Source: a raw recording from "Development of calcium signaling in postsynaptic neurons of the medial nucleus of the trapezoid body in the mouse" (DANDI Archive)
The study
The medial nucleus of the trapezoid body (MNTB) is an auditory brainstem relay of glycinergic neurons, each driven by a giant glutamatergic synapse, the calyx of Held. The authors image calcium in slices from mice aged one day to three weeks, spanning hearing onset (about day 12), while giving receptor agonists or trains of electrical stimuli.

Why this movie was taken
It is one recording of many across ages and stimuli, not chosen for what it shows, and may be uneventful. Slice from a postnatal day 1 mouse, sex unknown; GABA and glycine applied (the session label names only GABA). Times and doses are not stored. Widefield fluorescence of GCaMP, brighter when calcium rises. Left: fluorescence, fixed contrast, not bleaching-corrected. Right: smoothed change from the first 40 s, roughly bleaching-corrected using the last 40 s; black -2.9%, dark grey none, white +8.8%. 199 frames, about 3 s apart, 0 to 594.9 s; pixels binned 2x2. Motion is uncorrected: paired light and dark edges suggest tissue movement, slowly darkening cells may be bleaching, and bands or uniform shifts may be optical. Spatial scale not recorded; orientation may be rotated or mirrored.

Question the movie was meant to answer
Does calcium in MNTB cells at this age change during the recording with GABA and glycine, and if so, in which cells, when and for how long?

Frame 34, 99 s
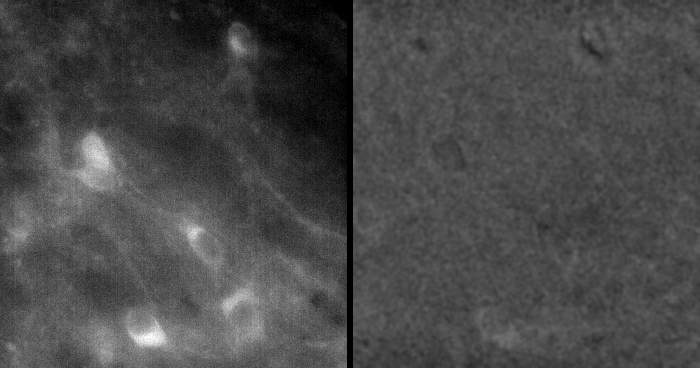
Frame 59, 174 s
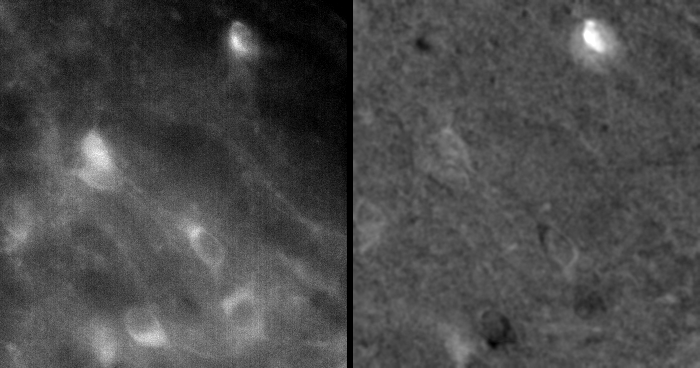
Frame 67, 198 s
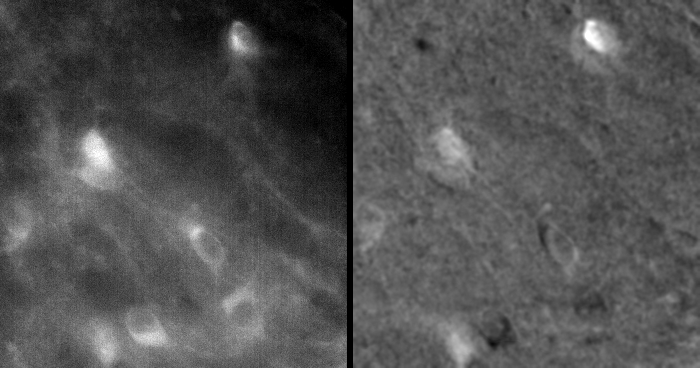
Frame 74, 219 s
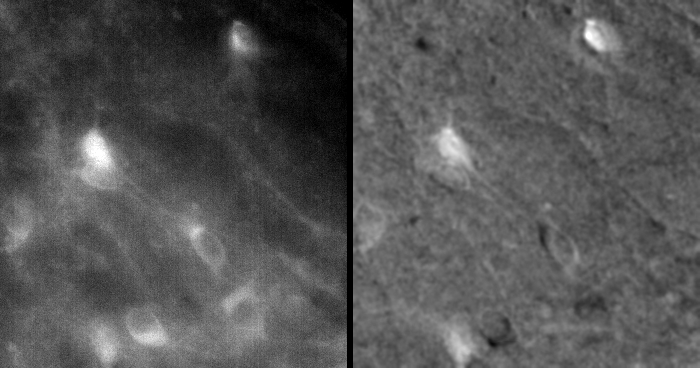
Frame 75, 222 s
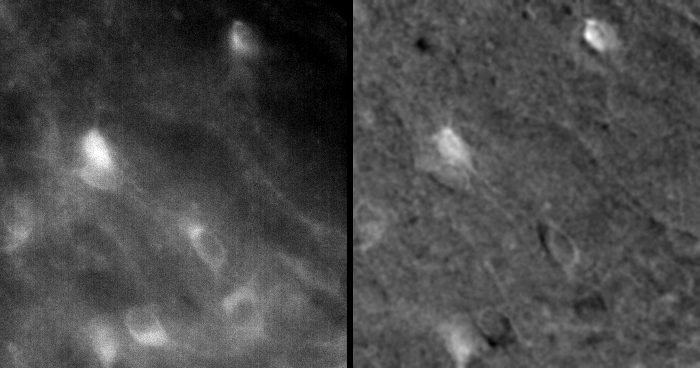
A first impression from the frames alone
Two neurons start calcium changes of opposite sign within one sample. Frames show the uppermost soma going from near baseline at 135 s to strongly raised at 150 s, while the lowest soma darkens across its body over the same interval. Earlier tracking placed both onsets at 132-135 s. Neither change has a matching opposite edge large enough to be displacement. Established: opening chloride channels can depolarize immature neurons with high internal chloride, or shunt them. Inference: neighbouring P1 cells may differ in chloride loading or resting calcium entry, so the same agonist excites one and silences another. A population average would partly cancel this. Acid quenching of GCaMP in the lowest cell is a rival explanation.

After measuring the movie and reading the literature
Same transmitters, opposite signals in newborn brainstem neurons
In one newborn mouse brainstem slice recorded for GABA and glycine, one of seven measured cell bodies lost about 30% of its calcium-sensor signal in the same 3-second sample in which another began to brighten, and recovered over two minutes later; the cause is untested.

The mechanism is untested: no pH, voltage, chloride, blocker or vehicle data exist here, and drug times are not stored. What is seen is narrower. Of seven somata measured, one falls clearly, one weakly, three rise and two show no clear early change.

The uppermost and lowest bright somata are both flat at frame 45 (132 s) and both changed at frame 46 (135 s), in opposite directions. The upper gains about 65% of its own background-subtracted signal and declines to baseline by about 282 s. The lower loses about 29%, holds near that floor until about 265 s, and returns within about 20 s, fastest near 279 s. The first reader's observation is therefore confirmed.

Processing is unlikely to have made it. The left panel shows it before any change-from-baseline calculation, contrast was fixed, saturation was negligible, and 2x2 binning cannot produce opposite signs. Local background subtraction matters, because the background dims 0.6-0.8% in the same frames, but the lower cell's fall remains after it. Tissue shift at onset was 0.3 px or less. The plateau image fits the baseline image times 0.72 far better than a blurred copy, with flux near 0.70 out to 2.2 radii.

Several measurements are less tidy. The nuclear area dims more than the cap (43% against 27%). The widest flux aperture is unreliable. The recovered image has shifted and changed shape, although its light returns to 0.95-1.06 of baseline. The cell was rising slowly beforehand. The cell was also chosen because it fell, so its distance from 514 other positions is descriptive.

One of five other movies gives a probable repeat, in one of four somata measured: a 24% fall over about 30 s, recovering by 240 s, in a drifting movie with the same subject id. Movies of other P1 subjects give no clean repeat, and absence at P14 was not properly tested.

The likeliest account is tonic calcium entry shut off in one cell while another was depolarised. Chloride loading is only one route; shunting, GABA-B receptors or lost drive would look alike. Acid quenching is the main rival: GABA and glycine acidify medullary neurons (cited in PMC12292292), and background and ring neighbour dim together with the cell. Its cell selectivity and sharp return count against it without excluding it.

The source paper reports only rises at P1 and averages 8-12 cells per slice, which would partly hide such a cell. The nearest opened papers show biphasic or variable GABA responses elsewhere; the closest LSO paper could not be opened. New case of a known kind, cause open.

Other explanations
1. Acid quenching of GCaMP by bicarbonate efflux through the opened channels (about 25%). For: GABA and glycine lower internal pH in rat medullary neurons (Luckermann et al. 1997, cited in PMC12292292); GCaMP is acid-sensitive (established knowledge); background and the ring neighbour dim in the same frames; nuclear area dims too. Against: 0-10% in other cells against 29%, and a rapid return (inference about acid kinetics). Not excluded.
2. Spontaneous change coinciding with, or unrelated to, the drug (about 10%). Drug time is not stored. Against: several cells change within 15 s.
3. Swelling diluting the sensor (about 4%). Widefield flux should be largely kept; it falls to 0.70 with little change of shape.
4. Defocus or movement (about 4%). Against at onset: shifts <=0.3 px and scale beats blur-only. A combined blur-plus-scale model was not fitted. Movement does affect the recovery phase.
5. Lamp, bleaching or background subtraction (about 2%): background dips only 0.6-0.8% and the signs are opposite.

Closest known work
Nearest opened: PMC13679670 (same dataset; reports the P1 rise, not the fall) and PMC13035435 (passages): GCaMP slices in which muscimol first raises baseline in some adult kisspeptin neurons and then suppresses activity; it is biphasic and in adult hypothalamus. What is left as new is one P1 MNTB cell falling while another rises, plus one probable repeat. Also opened by passages: PMC4482508, embryonic GnRH neurons differ in chloride loading, but responses are rises; PMC3158756, lowering pH cut the number of cultured neurons excited by muscimol, falls not found; PMC12292292, review supporting the acid rival. Tried but not open: PMC4120099, Kullmann et al. 2002, LSO GABA/glycine calcium responses, the likeliest place for a precedent, so novelty is unsettled; PMC2269505, Ehrlich et al. 1999.

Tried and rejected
Gamma 1.2 rejected for 1/1.2. Onset movement, blur-only defocus and saturation rejected for the lower cell; swelling made unlikely. Withdrawn from my first draft: that the fall is uniform over the cell, that light is lost equally at 3 radii, and that the interpretation is partly supported. Noise loss as proof of silencing: inconclusive. Candidate falls in rec_16244094, rec_16244095 and rec_16244153 rejected as drift or uncertain. Ten searches found no report of opposite-sign GABA/glycine calcium responses in neonatal MNTB.

